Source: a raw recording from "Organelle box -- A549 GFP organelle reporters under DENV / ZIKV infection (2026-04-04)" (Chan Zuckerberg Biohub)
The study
Live human lung adenocarcinoma A549 cells, each well carrying one GFP-tagged organelle marker, were imaged in 3D every 6 h on a spinning-disk confocal, uninfected or after adding Dengue or Zika virus. The GOLGA2 line has two wells per condition, with 18 fields per condition.

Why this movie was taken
It is one field of many in a systematic organelle survey, not chosen for what it shows. It comes from Dengue well B5. Left: GFP-tagged GOLGA2, a Golgi marker, as the archive's maximum projection, which may not span the whole cell depth (gamma 0.7; brightest parts can saturate). Right: label-free phase, one plane, reconstructed from brightfield. There are 5 frames, at 0, 6, 12, 18 and 24 h after the first; filming began a few hours after virus was added, exact delay and dose not given. Scale 0.352 µm per pixel. No channel reports which cells are infected; the machine-predicted nucleus and membrane channels are not shown. Cells can move, divide or detach unseen between frames. Bleaching, drift and focus are uncorrected. Fields of one well may overlap and are not independent replicates.

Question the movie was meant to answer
Do the Golgi marker's appearance and the cells' shape and number change over 24 h in a Dengue-exposed well, and how does this compare with uninfected and Zika wells?

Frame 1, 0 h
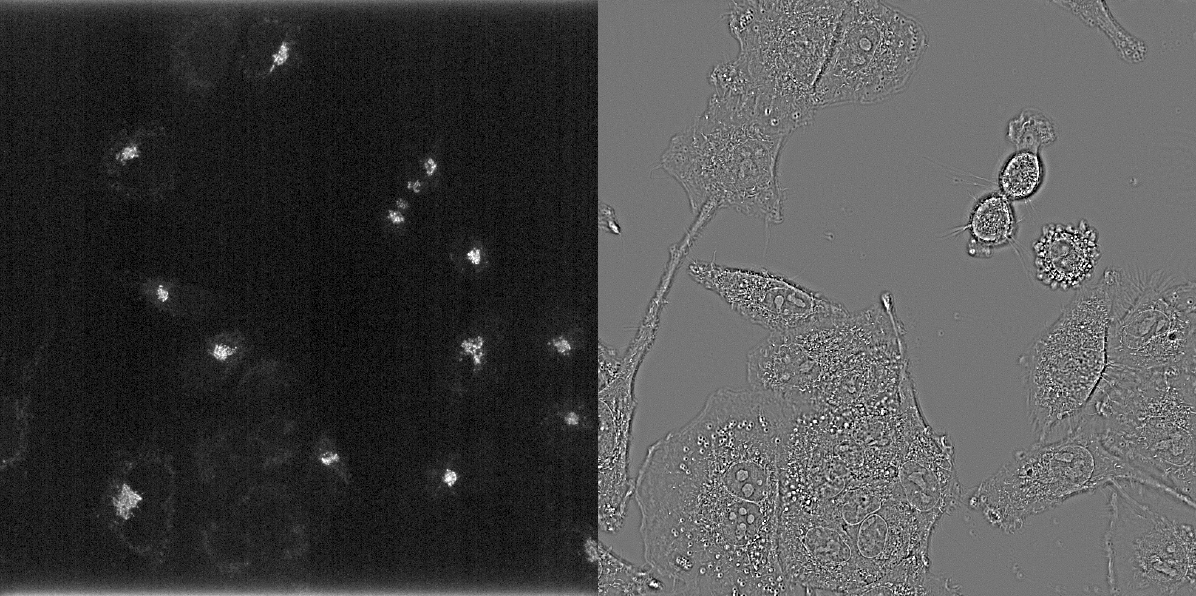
These A549 lung adenocarcinoma cells carry GFP-tagged GOLGA2 (GM130), a matrix protein on the cis-Golgi, where cargo arrives from the ER. In other work, dynein gathers Golgi stacks along microtubules near the centrosome, and matrix proteins help tether and link them into a ribbon. Dengue virus replicates on ER membranes, and its particles mature while passing through the Golgi, so the experiment asks whether exposure alters this organelle, cell shape or cell number.

Hours after virus was added, most marked cells still keep a compact Golgi: GOLGA2 forms one dense, granular juxtanuclear cluster, looser in one cell of the right-hand group. The broad, apparently binucleate cell at lower left has a single large cluster beside its nuclei. Several cells in the central island show only faint haze, probably from uneven marker expression.

Spread cells lie flat in islands with open space between them. Two small, rounded cells touching each other are probably daughters finishing division: each has a main GOLGA2 cluster plus a smaller one facing its sister, matching the twin clusters known from late-mitotic Golgi reassembly. A nearby rounded, blebbing cell retains one compact Golgi; it could be respreading, detaching or dying. Nothing here identifies infected cells, so this is a starting point, not evidence of a viral effect.

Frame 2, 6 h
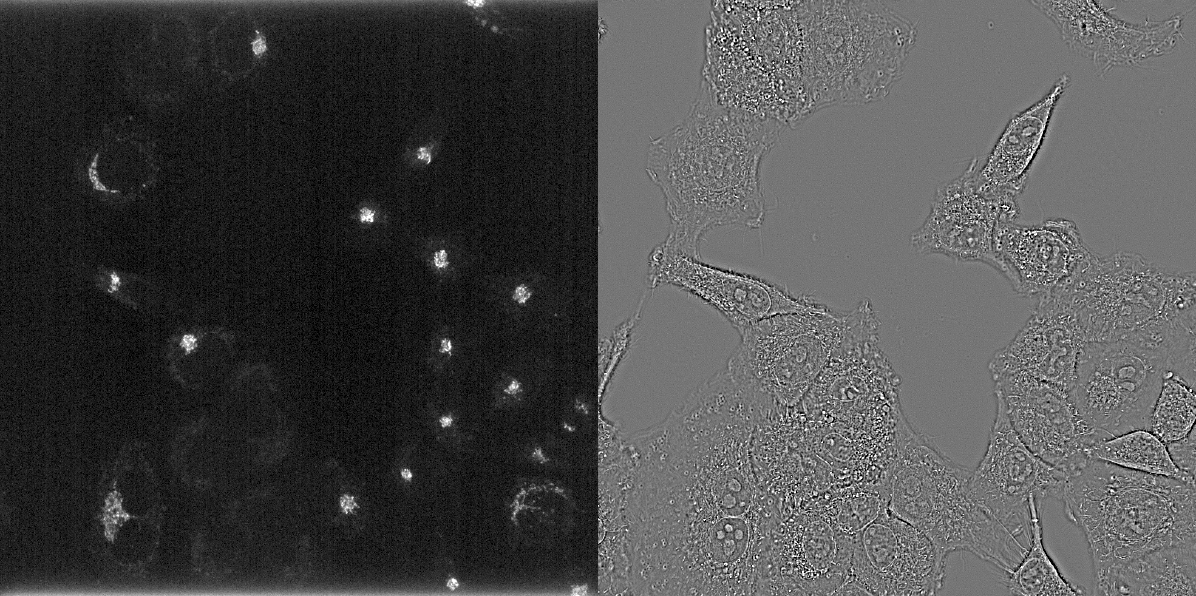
The two rounded cells have spread and each now carries a single compact juxtanuclear GOLGA2 cluster. This supports the earlier reading of daughters finishing division: their paired clusters have probably merged as microtubules drew the stacks together. The blebbing neighbour has also flattened, with a compact Golgi, so respreading now looks far likelier than death. All three adhere in a chain that joins the right-hand group.

That group holds more cells and more clusters than before and now meets the central island. Division, migration and entry from outside the field cannot be separated across a 6 h gap. Two small, thick cells near the edge have small, partly split clusters and may be recent daughters.

Golgi shape differs in two spread cells. In the upper-left island, a compact cluster has become a crescent along the nucleus; at lower right, a broad cell has an open network curving around its nucleus. Cell spreading, cell-cycle state or infection could underlie either, but most clusters stay compact, so there is no field-wide Golgi dispersal.

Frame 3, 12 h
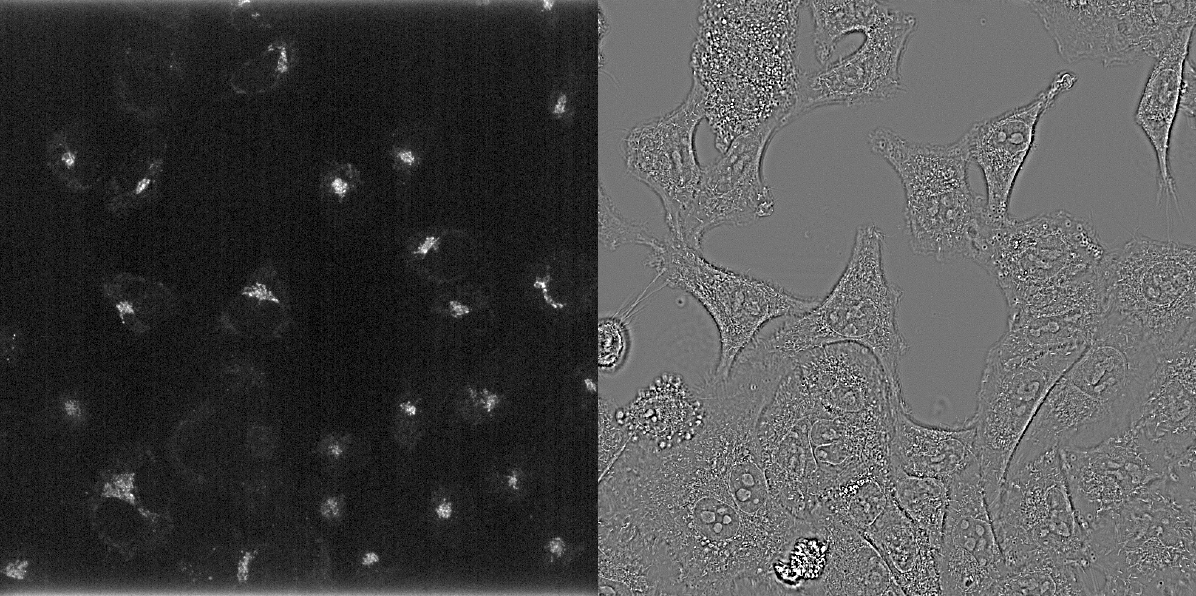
The population is still dividing and moving, and the Golgi changes seen earlier look reversible. Where the upper-left cell held a crescent, two smaller cells now each carry a compact GOLGA2 cluster, so it has probably divided. Its crescent may therefore have been a pre-division shape rather than viral damage. The open network at lower right is also gone, replaced by compact clusters, though cell identity there is uncertain.

A cell above the central island has pushed a pointed protrusion into open space, its fan-shaped Golgi on that side of the nucleus. In other migrating cells, this placement helps direct secretion toward the front.

At the left edge, a rounded cell with only faint puncta and retraction fibres could be in mitosis, when Golgi stacks disassemble. The blebbing cell beside it keeps one hazy cluster, which argues against that dispersed stage; it may be respreading, as another blebbing cell did by 6 h, or dying. A shrunken, refractile body on the lower island has no clear cluster and is probably dying. In the top-left island, a cell with little GOLGA2 signal has become packed with granules, which were already building up at 6 h; lipid droplets, lysosomes or lamellar bodies are possible.

More clusters are visible, partly through entry at upper right. One far-right Golgi is drawn into a strand, but most remain compact: there is still no shared Golgi response.

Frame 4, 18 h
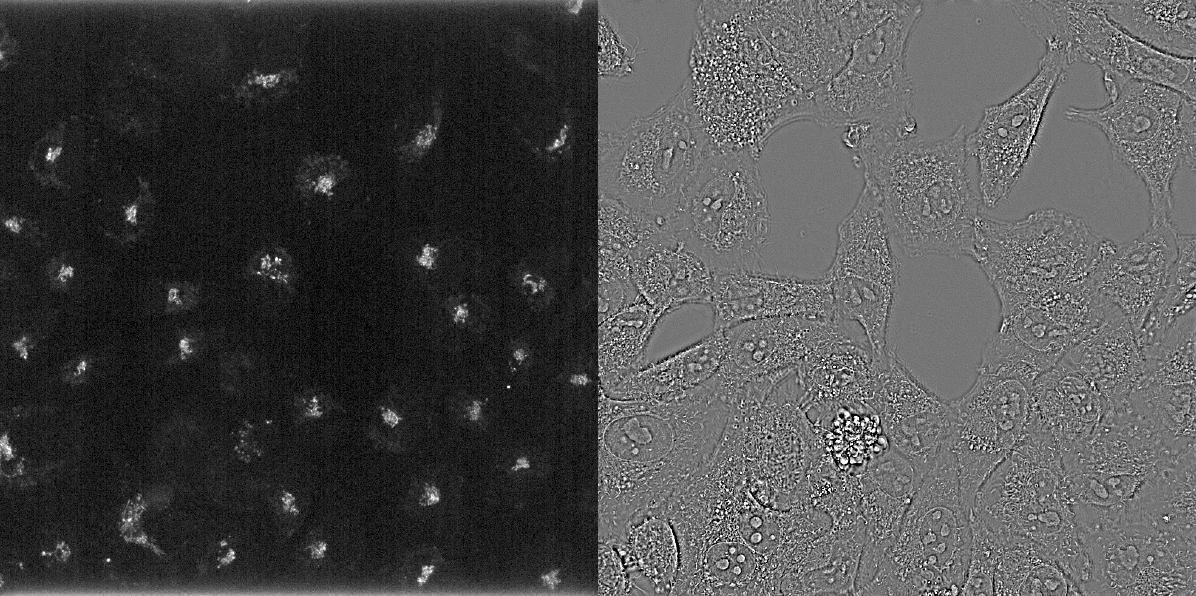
The population keeps dividing and closing its gaps, and its Golgis are beginning to loosen as a group. The typical marked cluster now fills less of its own outline, about 76% against 85% at 12 h. The shift is modest, and most Golgis still sit as one cluster beside the nucleus.

At the left edge, where a mitosis-like cell and a blebbing cell sat, flat cells now carry several small, compact GOLGA2 clusters. The mitosis-like cell has probably divided, and the blebbing one has probably respread, perhaps after dividing too; migrants could have contributed. Two similar clusters farther in may be daughters of the spread cell there.

The cell with the pointed protrusion now bridges to the group above. Its Golgi, probably the former fan, has become a loose set of pieces beside the nucleus. Ribbon remodelling before mitosis, reorientation after contact or infection could each explain this. The binucleate cell's Golgi curves along a nucleus, and in the upper group one has stretched into a band.

A heavily blebbed body on the central island coincides with scattered GOLGA2 puncta. Scattered puncta also occur in mitosis, but mitotic cells round up smoothly, so the blebbing points to apoptosis, in which caspases are known to cut golgins. Whether this is the earlier refractile body is unclear.

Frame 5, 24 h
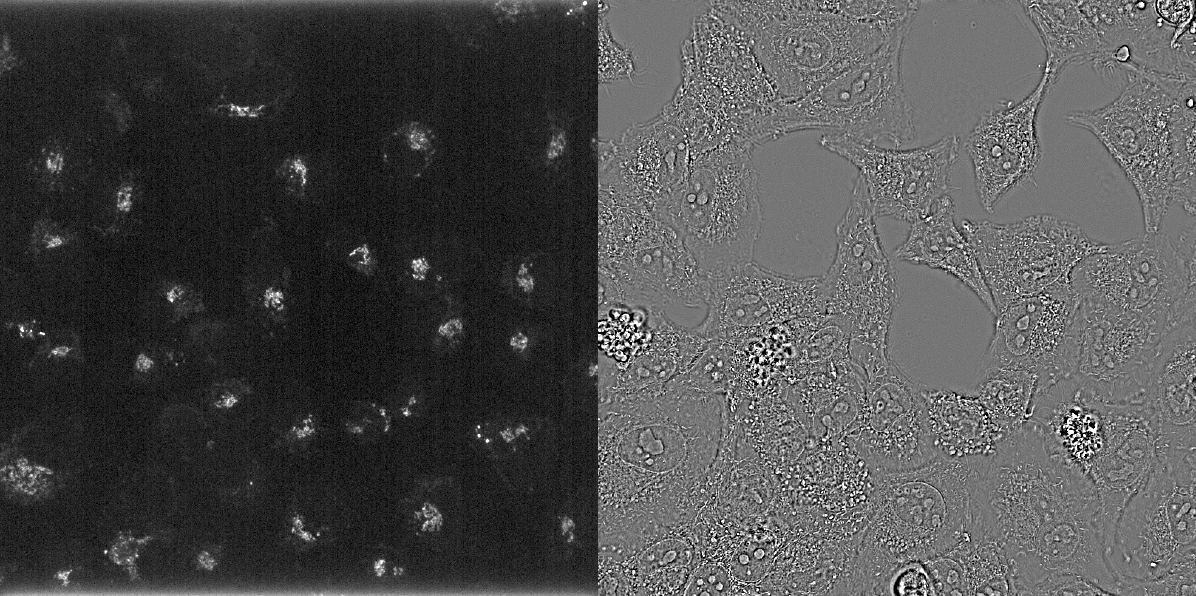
Golgi loosening is now widespread among living cells, and more cells appear to be dying. Most marked Golgis are still single juxtanuclear clusters, but they look open and granular. The typical cluster fills about 68% of its outline, down from 76% at 18 h and 85% at 12 h.

Three heavily blebbed bodies sit at the left edge, on the central island and in the right-hand group, against one at 18 h. Each coincides with scattered GOLGA2 puncta, though these are faint in the central body. Mitosis also scatters puncta, so it is the heavy blebbing that makes apoptosis likelier. Dengue toxicity, light stress or ordinary turnover could be responsible. A flatter cell with a beaded rim, close to the right-hand body, holds split Golgi pieces. A rounded cell at the bottom lacks a clear cluster and could be mitotic or dying.

The bridging cell's pieces have gathered into one cluster without visible division, so its loosening was probably reversible; if this is the same cell, its nucleus and Golgi have swapped order along its length. Beside it, two smaller, tapered cells, each with its own cluster, replace a broad cell that probably divided.

The widest network lies at the left edge, beside the single large nucleus of another cell. The binucleate cell's Golgi is a smaller, branching cluster by its nuclei, and an upper cell's is drawn into a thin strand. No signal reports infection, so neither loosening nor death can be assigned to Dengue here.

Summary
GOLGA2 marks the cis-Golgi, which receives cargo from the ER. In other work, microtubules and dynein gather its stacks beside the nucleus, and the ribbon is remodelled as cells spread, move and divide. At 0 h most marked cells held one dense juxtanuclear cluster, and two touching rounded cells, probably late-dividing daughters, carried paired clusters, as known from late mitosis (PMC5879097). By 6 h they had spread with one cluster each, and a blebbing neighbour had flattened. At 6 to 12 h a crescent-shaped Golgi gave way to two compact clusters, probably after division. The islands then spread and merged through division and migration. Golgis stayed compact as a group through 12 h, began to loosen at 18 h and were widely open and granular by 24 h, though still juxtanuclear. At 18 h one heavily blebbed body coincided with scattered puncta, and by 24 h there were three, probably apoptotic.

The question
The movie answers the first part. Between 0 and 24 h, marked Golgi clusters more than doubled, from about 16 to about 40, and cells spread from roughly 57% to 87% of the field. Division and entry from outside both probably contributed, and the clusters miss poorly marked cells. The typical cluster filled 83 to 88% of its outline through 12 h, then 76% at 18 h and 68% at 24 h. A second Dengue field of the same well loosened similarly, to 69%. One field from each of two uninfected wells stayed at about 87% at 24 h while also filling with cells, so crowding or imaging exposure alone is an unlikely cause. One field from each of two Zika wells also loosened by 24 h, to 65% and 73%, and many of their cells became vacuolated or blebbed. Heavily blebbed refractile bodies were not found in the two uninfected fields. In other cell lines, Dengue and Zika infection disperse GM130 by 48 h (PMC8648732). The pattern fits a viral effect, but one or two fields per well and unmarked infection cannot prove it, and no single loosened or dying cell can be assigned to Dengue.

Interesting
1. Blebbing cells may have two outcomes that Golgi state predicts. The 0 h blebbing cell kept a compact Golgi and respread by 6 h, and one at 12 h with an intact cluster had probably respread by 18 h, whereas late blebbed bodies coincided with puncta, faint in the central one. Puncta alone do not mean death, since mitotic cells show them too. Confidence is moderate for the pairing, low for prediction, because the 24 h bodies have no follow-up. Imaging every few minutes with caspase and DNA reporters would test it.

2. An upper-left cell with little GOLGA2 signal filled with granules from 6 h, was most densely packed at 12 h, and that region looked less granular by 24 h. Lipid droplets, lysosomes or lamellar bodies could accumulate and clear, or the cell could have moved or been overlain. Confidence is moderate for the change, low for its cause; lipid and LAMP1 labels plus Dengue NS3 staining would separate these.

3. Golgi size may scale with cell or nuclear size. The large binucleate cell began with an unusually large cluster, and the widest 24 h network, at the left edge, belongs to a cell with one very large nucleus. Confidence is low; measure Golgi volume against DNA content in 3D across uninfected fields.

